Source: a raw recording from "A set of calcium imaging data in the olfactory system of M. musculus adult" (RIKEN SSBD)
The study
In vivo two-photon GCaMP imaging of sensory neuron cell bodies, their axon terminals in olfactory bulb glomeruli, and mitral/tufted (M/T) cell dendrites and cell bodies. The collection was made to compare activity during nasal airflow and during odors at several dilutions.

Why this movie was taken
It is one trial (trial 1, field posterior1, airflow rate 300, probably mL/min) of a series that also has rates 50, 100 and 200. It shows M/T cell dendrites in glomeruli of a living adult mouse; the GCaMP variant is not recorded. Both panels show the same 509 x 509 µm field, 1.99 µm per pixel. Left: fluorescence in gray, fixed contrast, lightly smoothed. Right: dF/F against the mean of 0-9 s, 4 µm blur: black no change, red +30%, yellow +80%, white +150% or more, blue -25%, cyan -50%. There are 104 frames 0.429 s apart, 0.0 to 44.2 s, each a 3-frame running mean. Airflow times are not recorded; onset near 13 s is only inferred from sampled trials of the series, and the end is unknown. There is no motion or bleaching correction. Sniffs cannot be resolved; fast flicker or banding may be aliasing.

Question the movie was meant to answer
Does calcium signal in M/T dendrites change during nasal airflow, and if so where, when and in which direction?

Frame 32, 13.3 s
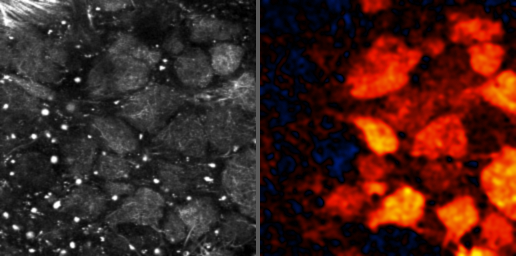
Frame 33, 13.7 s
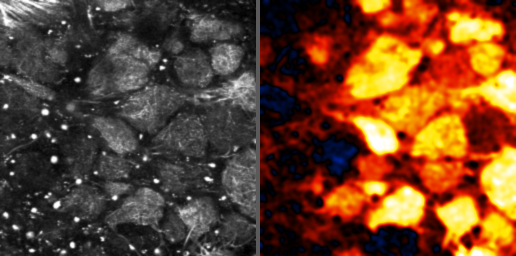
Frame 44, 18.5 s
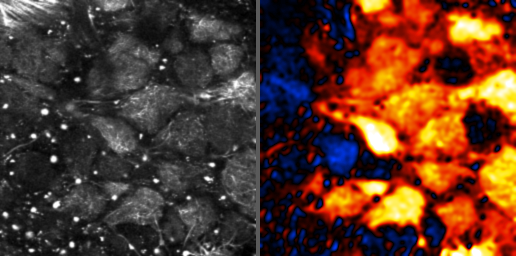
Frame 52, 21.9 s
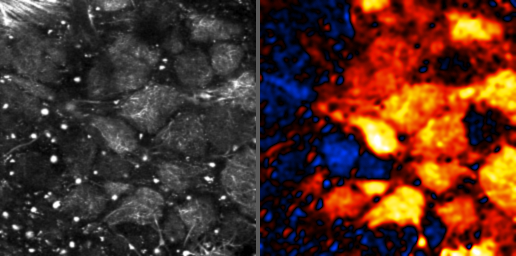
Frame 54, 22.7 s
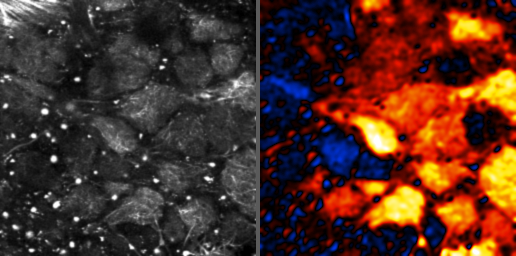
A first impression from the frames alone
One glomerulus is slowly suppressed during the response, recovers about 2 s after the general decline, then stays raised. Seen: its M/T tufts sink from about -5% to -15 to -20% while neighbours are strongly excited. They hold there, reach the mean only by 26.6 s, reach about +20% at 29.6-31.3 s and again near 35.6 s, and are still raised near the end. Known: short-axon and periglomerular circuits can inhibit selected glomeruli. Inferred: the suppression is slower and outlasts excitation, so it could be lateral inhibition with rebound or loss of breathing-related drive. The notes report the same fall in two other trials at this rate and a shallower one at lower rates. The late rise may partly be its own slow activity. Haemodynamic dimming has a similar slow time course, though the match to the domain border argues against it.

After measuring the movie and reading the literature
Strong nasal airflow quiets one smell glomerulus
While strong air flow through one mouse's nose excites about half or more of the imaged smell centre, one small unit grows dimmer and steadier in every strong-flow recording examined, then brighter than before once the response ends; why is untested.

The cause of this effect could not be tested: there is no terminal imaging, drug block, calcium-independent channel, no-flow trial or valve record. What follows is one glomerulus in one field, in six movies.

Each glomerulus gathers the axons of one type of smell neuron, and mitral and tufted cells carry its output. Nasal airflow brightens about two thirds of this field early and about half later at rate 300. One glomerulus, left of centre, darkens instead.

The observation holds. In 3 of 3 movies at rate 300 it falls to about -23 to -25%, reaches baseline near 27 s and rises to about +33%; the single movie at 200 shows -15% and +23%. At 100 the dip, -6%, is within noise, and at 50 it is absent. A smaller mask or subtraction of the surround deepens it. The supplied display was a 3-frame average, baseline-normalised, with an uncertain black level. These can smooth timing and rescale percentages, but would not create opposite phases in one domain at high rates only. Rate is confounded with session time as far as I can tell.

An optical contribution is likely but small: bright puncta dim by 2-4% on average at rate 300, at most 7% near the target, and lateral drift is as large at 50 without a dip.

The domain also fluctuates less during flow, below every baseline window in 5 of 5 movies at 100 or above and 0 of 1 at 50. That suggests lost ongoing activity. But relative to remaining light the fall is only 24% in the main movie (43-72% in the others), some strongly excited tiles become steadier too, and left-strip tiles dip without doing so consistently. I treat it as supporting, not decisive.

Inhibition from other glomeruli fits because the dip broadly follows sustained excitation, though 200 and 300 have similar field excitation and different depths. At 50 the opening burst and the tapered neighbour are equally strong without a dip, so neither suffices there. Loss of sensory drive fits equally: suppressed calcium was nearly always mirrored in glutamate elsewhere (PMC8059884).

The glomerulus is the deepest case, not the only one: 13 of 304 tiles dip repeatedly, including a strip at the left edge.

The likely source paper was not readable. The nearest paper opened, PMC13066794, already reports odor-suppressed mouse glomeruli that rebound; PMC11908152 reports suppression growing with excitation. What remains is an airflow example with apparent rate dependence: a new case of a known kind. Randomised rates with terminal or glutamate imaging would decide the mechanism.

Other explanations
1. Blood absorption, focus or movement as the main cause, about 10%. Against: three nearby puncta change +0.3 to -6.9% at 300; the 0.25-0.45 px lateral shift is as large at 50 with no dip and persists after the dip; dimming does not explain a +23 to +33% rise. For: puncta dim 2-4% on average at 300 and hardly at lower rates, so part of the dip is probably optical and flow-related; axial shift was not measured.

2. Chance slow activity, under 2%: 4 of 4 movies at 200-300 agree.

3. Undershoot after a hidden ON response: some neighbours do this, but the target shows -8 to -13% at 13.2-14.6 s at 300. At 200, 100 and 50 it shows +2.6 to +6.5% then, so a weak ON response or stray light is not excluded at those rates.

4. Out-of-focus light from neighbours: subtraction deepens the dip, so stray light hides rather than creates it. It and indicator decay may slow the trace, so "slower than excitation" is not a synaptic time constant.

5. Session time or anaesthetic state instead of rate: field offsets group by rate, and 200, 100 and 50 have one movie each. This could contribute to the grading and cannot be excluded.

6. Aliased sniffs: the fluctuations may be aliased breathing-locked activity; their true rate is unknown.

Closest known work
Nearest: PMC13066794 (opened, passages read): mouse M/T glomerular dendrites, GCaMP6f, awake; anticorrelated ON and OFF ensembles, rebound excitation of glomeruli after suppression, persisting after odor; release of inhibition proposed. Same: suppressed-then-raised glomeruli. Differs: odors, not nasal airflow at several rates. Left as new: only the airflow case and its apparent rate dependence, in one field.

PMC11908152 (opened): suppression scales with excitation across odor concentration in M/T glomeruli (18 of 27 preparation-odor pairs). Differs: odor.

PMC8059884 (opened): suppressed M/T calcium nearly always accompanied by suppressed glutamate; inhalation sometimes lowered glutamate, attributed to clean air. Supports the loss-of-drive alternative.

PMC12506969 (opened): airflow activates the bulb broadly; inhibition and airflow discrimination.

PMC13116878 (opened): stable glomerulus-specific basal activity, partly airflow-driven.

PMC5719977 (opened): continuous odor backgrounds; less close.

PMC6474342 (Economo 2016) and PMC6596515 (Wu 2017, airflow patterns) could not be opened; either may already show this.

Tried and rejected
Lateral motion: as large at rate 50 without a dip. Dimming as the whole cause: puncta change too little. Chance: beyond baseline windows and repeated. Mask or stray light creating the dip: core ROI and surround subtraction deepen it. Tapered neighbour alone: strong at 50 without a target dip, one movie. Exponential recovery constants: poorly constrained, 8-51 s, not used. Uniqueness: rejected. Loss of fluctuation as a signature of suppression: weakened, since excited tiles also show it and left-strip tiles do not. The resampling p value in a check mixed baseline with the elevated late period; replaced by baseline-only windows.

